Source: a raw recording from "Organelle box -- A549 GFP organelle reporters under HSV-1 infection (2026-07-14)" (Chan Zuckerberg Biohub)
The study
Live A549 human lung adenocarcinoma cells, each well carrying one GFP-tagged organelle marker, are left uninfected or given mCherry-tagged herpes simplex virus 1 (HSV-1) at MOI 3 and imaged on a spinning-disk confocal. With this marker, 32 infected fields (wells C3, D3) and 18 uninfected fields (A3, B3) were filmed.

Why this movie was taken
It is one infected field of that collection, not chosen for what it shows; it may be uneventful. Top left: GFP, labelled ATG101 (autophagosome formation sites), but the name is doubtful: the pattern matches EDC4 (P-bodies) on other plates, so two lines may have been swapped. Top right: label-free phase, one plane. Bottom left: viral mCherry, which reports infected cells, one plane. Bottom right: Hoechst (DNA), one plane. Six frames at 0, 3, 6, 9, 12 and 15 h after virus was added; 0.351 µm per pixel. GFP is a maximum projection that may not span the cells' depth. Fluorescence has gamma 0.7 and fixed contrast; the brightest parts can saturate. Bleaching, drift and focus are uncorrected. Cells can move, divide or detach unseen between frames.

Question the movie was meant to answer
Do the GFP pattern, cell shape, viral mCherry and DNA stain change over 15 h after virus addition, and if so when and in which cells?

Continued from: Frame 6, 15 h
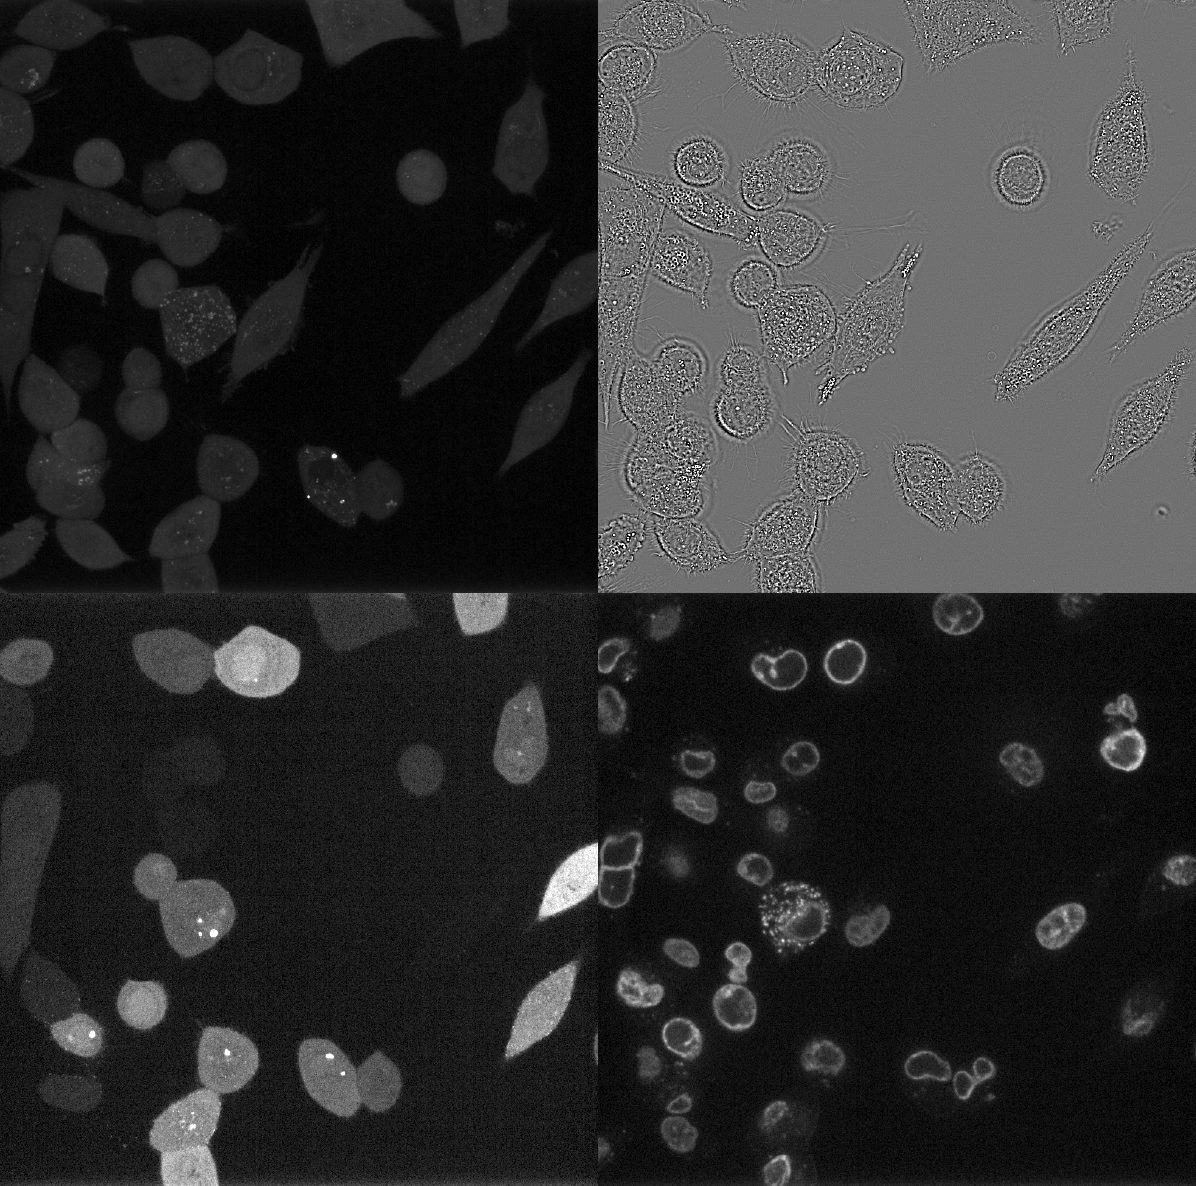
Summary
HSV-1 delivers its DNA to the host nucleus, where it is transcribed and copied. Viral proteins then remodel the A549 cell. At 0 h the cells are spread, with textured oval nuclei and no detectable mCherry. By 3 h several have shortened or rounded, still mCherry-negative. Four hosts express detectable mCherry at 6 h, about a dozen clearly at 9 h, about 20 at 12 h and about two dozen at 15 h, some barely above background. From 9 h many nuclei become hollow Hoechst rims, which fits replication compartments displacing chromatin outward. Bright mCherry spots lie within some nuclei from 9 h, and by 15 h one speckled nuclear cluster has become a few large spots. Cells cover 61% of the field at 0 h and 32% at 15 h, while uninfected fields fill in; some hosts nevertheless stay spread and two early hosts taper into spindles again. Diffuse GFP falls by about 45%. No host visibly lyses, so release of virus is not shown.

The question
Largely answered. Viral mCherry changes clearly: absent at 0 and 3 h, then rising at different times from 6 to 15 h. DNA changes clearly in many hosts, with rims distinct at 9 h and common at 12 and 15 h, sometimes before obvious mCherry; two uninfected fields keep textured nuclei and still divide. General Hoechst dimming is not viral, since it occurs there too. Shape changes begin at 3 h and spread by 9 h. Uninfected cells spread instead, so contraction goes with virus addition, although some cells round before detectable mCherry and others express it when spread. The GFP pattern has two parts. Diffuse GFP falls from 6 h in all four infected fields compared, but holds in both uninfected ones, and it falls even in cells with little or no mCherry; host shutoff is a probable cause. Puncta thin out in uninfected cells as well, so that loss cannot be credited to virus. Individual cells differ: the granule-bearing host keeps puncta and the punctum-rich cell loses most of its large ones. Doubtful marker identity and focus changes limit what the puncta mean.

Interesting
1. The punctum-rich cell goes from dozens of bright GFP puncta at 0 h to a few at 9 and 12 h, and one dominant spot plus small ones at 15 h. The loss begins before mCherry is clear. Another host shows a GFP mesh around its nucleus at 12 h only. Condensates may merge or dissolve; moderate confidence in the changes, low in mechanism. Film every few minutes with mock controls, and stain for EDC4, ATG13 and DCP1A.

2. An attached sheet-edge cell is mCherry-negative with a textured nucleus at 15 h, and the long open-space spindle shows only a trace. They could have restricted the genome or merely lag; in fibroblasts, cells exposed to HSV-1 vary widely in onset and some infections abort (PMC6570482). Both lose about half their diffuse GFP, which hints at exposure to virus. Confidence is high in the delay, low in cause. Detect viral genomes and ICP4 in the same cells, and follow longer.

3. Nuclear mCherry shifts from speckles to large spots in the granule-bearing host. Assemblies may coalesce, or the tagged protein may aggregate; moderate confidence in the shift. Test with z-stacks, FRAP, ICP8 and capsid staining, and a polymerase inhibitor.

